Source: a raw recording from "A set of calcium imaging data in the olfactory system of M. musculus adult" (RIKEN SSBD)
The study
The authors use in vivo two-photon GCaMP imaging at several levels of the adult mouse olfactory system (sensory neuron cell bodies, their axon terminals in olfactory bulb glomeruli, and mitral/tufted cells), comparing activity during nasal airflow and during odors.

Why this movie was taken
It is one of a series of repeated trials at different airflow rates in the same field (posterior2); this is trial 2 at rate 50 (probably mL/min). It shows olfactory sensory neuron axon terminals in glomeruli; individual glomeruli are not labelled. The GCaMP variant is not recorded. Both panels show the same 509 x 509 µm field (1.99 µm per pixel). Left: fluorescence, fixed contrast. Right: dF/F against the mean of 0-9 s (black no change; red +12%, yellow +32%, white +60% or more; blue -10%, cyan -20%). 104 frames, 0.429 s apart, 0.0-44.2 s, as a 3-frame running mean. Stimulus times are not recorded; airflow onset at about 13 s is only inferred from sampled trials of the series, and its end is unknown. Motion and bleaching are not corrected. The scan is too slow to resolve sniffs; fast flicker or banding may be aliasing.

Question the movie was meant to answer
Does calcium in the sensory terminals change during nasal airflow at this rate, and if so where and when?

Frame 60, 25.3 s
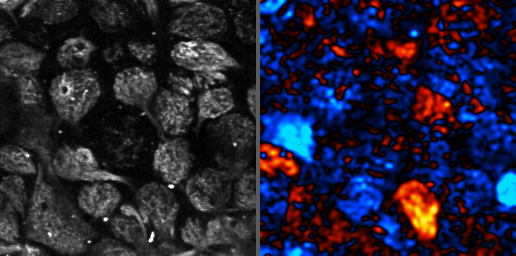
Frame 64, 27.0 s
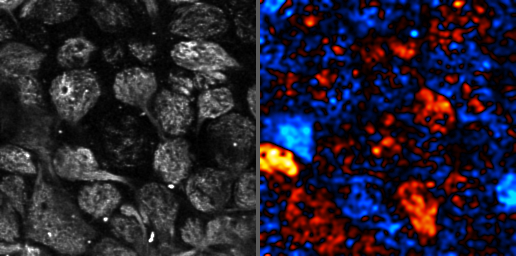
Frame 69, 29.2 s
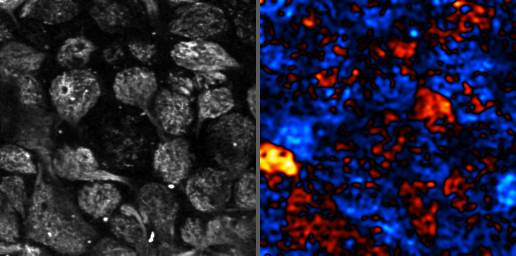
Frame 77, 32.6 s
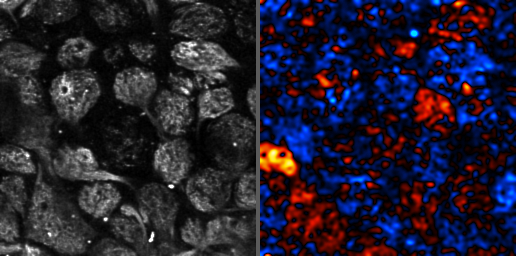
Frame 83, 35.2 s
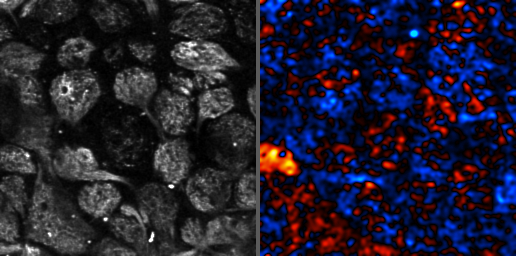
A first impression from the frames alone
A quiet channel responds only about 11 s after the first responses, as a probable airflow-offset response. Frames: its terminals show no rise during the early burst. They begin to rise near 24.5 s, climb over about 3 s to roughly 35% on average near 28 s, then fade over about 15 s. The earlier notes record the same timing in repeat trials, so chance firing is unlikely. Inference: sensory axons of one receptor type may be driven when flow stops. Possible causes are rebound from reduced firing, return of ambient odor that clean flow had displaced, late odor arrival, or a breathing change. An offset-selective input at the sensory-terminal level is not predicted by the background, which frames airflow as an excitatory drive. The offset time is inferred, not recorded.

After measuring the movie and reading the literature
Nerve endings that brighten when airflow seems to stop
In a mouse's olfactory bulb, one cluster of smell-nerve endings stays dark or dims while air probably flows through the nose, then brightens for many seconds just after other clusters suggest the flow has stopped, in all six recordings examined.

The decisive test, changing how long the air flows, could not be run: valve times are not recorded, every trial has similar timing, and no no-flow trial was available. The link to flow offset is therefore inferred.

The observation itself is confirmed. An oval glomerulus at the left edge takes no part in the early burst, turns upward at 24.3 s, peaks near 28 s (+58% on the linearised gray panel, about +32% on the colour scale) and halves in about 8 s. The step is over ten times the largest baseline step, and it is absent from the surrounding ring; drift is 0.2 px. A late rise occurs in 6 of 6 movies at four flow rates, and exceeds that trial's baseline beyond the ring in 5 of 6.

Timing favours offset. A driven glomerulus breaks downward at 22.5-23.8 s, and the oval breaks upward afterwards in 6 of 6 movies, with separate confidence intervals in 5 of 6. Against this, the lag varies from 0.3 to 2.0 s, two rate-50 movies creep upward before the break, and another large glomerulus does not mark the same offset at rate 50. A fixed delay remains possible, although slow odor transit should become faster at higher flow, and onset instead becomes slightly later.

Is the channel quiet during flow? In this movie nearly so: the raw dip is mostly shared with its surroundings. Beyond the ring, a dip is clear in 4 of 6 movies, largest where the starting level is highest. That starting level climbs 2.46-fold from the first rate-50 trial to the rate-300 trial, while none of 11 comparison regions grows more than 1.10-fold. The apparent loss of the response at high flow is largely this rising denominator: the absolute rise stays between 0.10 and 0.155. Rate and probable recording order cannot be separated.

The cause is untested. I favour return of something flushed by the air, such as odor, humidity or temperature, onto axons with tonic activity. Simple rebound is weak: a deeper-dipping patch does not overshoot, and the movie with the largest dF/F overshoot has no dip beyond its ring. Pressure, breathing and presynaptic release remain open. The claim covers one glomerulus in one field.

The record holds no paper text, and the probable source, Iwata et al. 2017, was not readable. The nearest paper opened, PMC6768483, already reports sensory glomeruli responding more to odor removal than onset, and one losing its signal in clean air then firing when vacuum resumed. What remains is a nasal-flow version lasting many seconds, with a selectively climbing resting level.

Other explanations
1. Return after flushing (ambient or body odor, humidity, temperature). For: slow rise of about 3 s; selective growth of starting level. Against: no direct evidence; a flushed tonic signal should dip, and 2 of 6 movies show no clear ring-subtracted dip. About 0.45.
2. Pressure or flow-drop response, or changed breathing. For: pressure-sensitive OSN glomeruli are published. Against: peak 4-10 s after the presumed offset is slow. Not testable. About 0.15.
3. Fixed delay or late odor regardless of offset. For: duration never varied; early creep in 2 of 6. Against: onset moves only 23.9-25.2 s over a 6-fold flow range and gets later, not earlier, whereas transit should shorten. About 0.15.
4. Intrinsic rebound from reduced firing. Against: the patch dipping to -40% does not overshoot, the largest dip (300_3) has the smallest overshoot, and 50_1 has the largest dF/F overshoot with no ring-subtracted dip. About 0.07.
5. Release from presynaptic inhibition by neighbours. For: their activity falls. Against: other dipped glomeruli do not overshoot. About 0.1.
6. Motion, focus, bleaching, averaging, splice: checks. About 0.02. The remainder is unknown.

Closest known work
Nearest, opened: PMC6768483, mouse OSN glomeruli with GCaMP6f. At 0.1% odor, 50.6% of 149 lateral-bulb glomeruli responded more to odor removal than to onset; with clean air, a ventral-lateral glomerulus lost its breathing signal during air delivery and was strongly activated when vacuum resumed, attributed to pressure change. Same: OSN input, a subset of glomeruli, low signal during air, strong activation after. Different: external air plus vacuum in breathing mice. Left as new: a rise after apparent nasal-flow offset without a recorded vacuum step, lasting many seconds, with a resting level that climbs over the series.
PMC7335155 (opened, passages): antagonism between odors in OSN terminals and cell bodies; no airflow offset in the passages read.
PMC7378796 (opened, passages): OSN sniff-locking, cites Iwata 2017; no offset response in the passages read.
PMC9352350 (opened, passages): odorant maps; nothing on offset in the passages read.
PMC10904487 (opened): my search words had no match.
PMC6397952 (abstract only): mitral/tufted cells selective for concentration decrease, likened to OFF cells; postsynaptic.
PMC3578271 (abstract only): juxtaglomerular neurons encode odor offset; postsynaptic.
PMC3027679 (abstract only): nasal flow rate reshapes rat bulbar odor responses.

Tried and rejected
- 'Suppressed in every movie' (my first draft): narrowed. Ring subtraction leaves no dip in 50_1, a marginal one in 50_2, and clear ones in 4 of 6. Out-of-focus signal from dimming surroundings can produce the rest.
- Rate dependence: dF/F overshoot falls from +69% (50_1) to +6.5% (300_3). Not accepted as a flow effect: the baseline denominator grows 2.46-fold, the absolute rise is 0.103-0.155, and rate follows probable recording order (trial numbers, field shift). A ceiling on GCaMP brightness is also possible.
- Spill from neighbours: ring and adjacent patch do not rise above baseline in the main movie.
- Field-wide rebound: other regions passing the threshold in some movies mostly only return toward baseline; a weak patchy rise near rows 141-163, columns 125-130, in a very dim glomerulus was not pursued.
- Display contrast differing between movies: 9 of 11 comparison ROIs change by no more than 10% first to last.
- Processing: the 3-frame running mean can shift an edge by about 0.4 s, so the 0.3-0.5 s lags in 50_1 and 50_2 are not secure, but it cannot create a rise lasting over 10 s. The mean of 0-9 s as F0 does distort percentages across movies; absolute values were therefore checked. Frame excerpting did not matter, as all 104 frames were measured. The movie is a single optical plane.

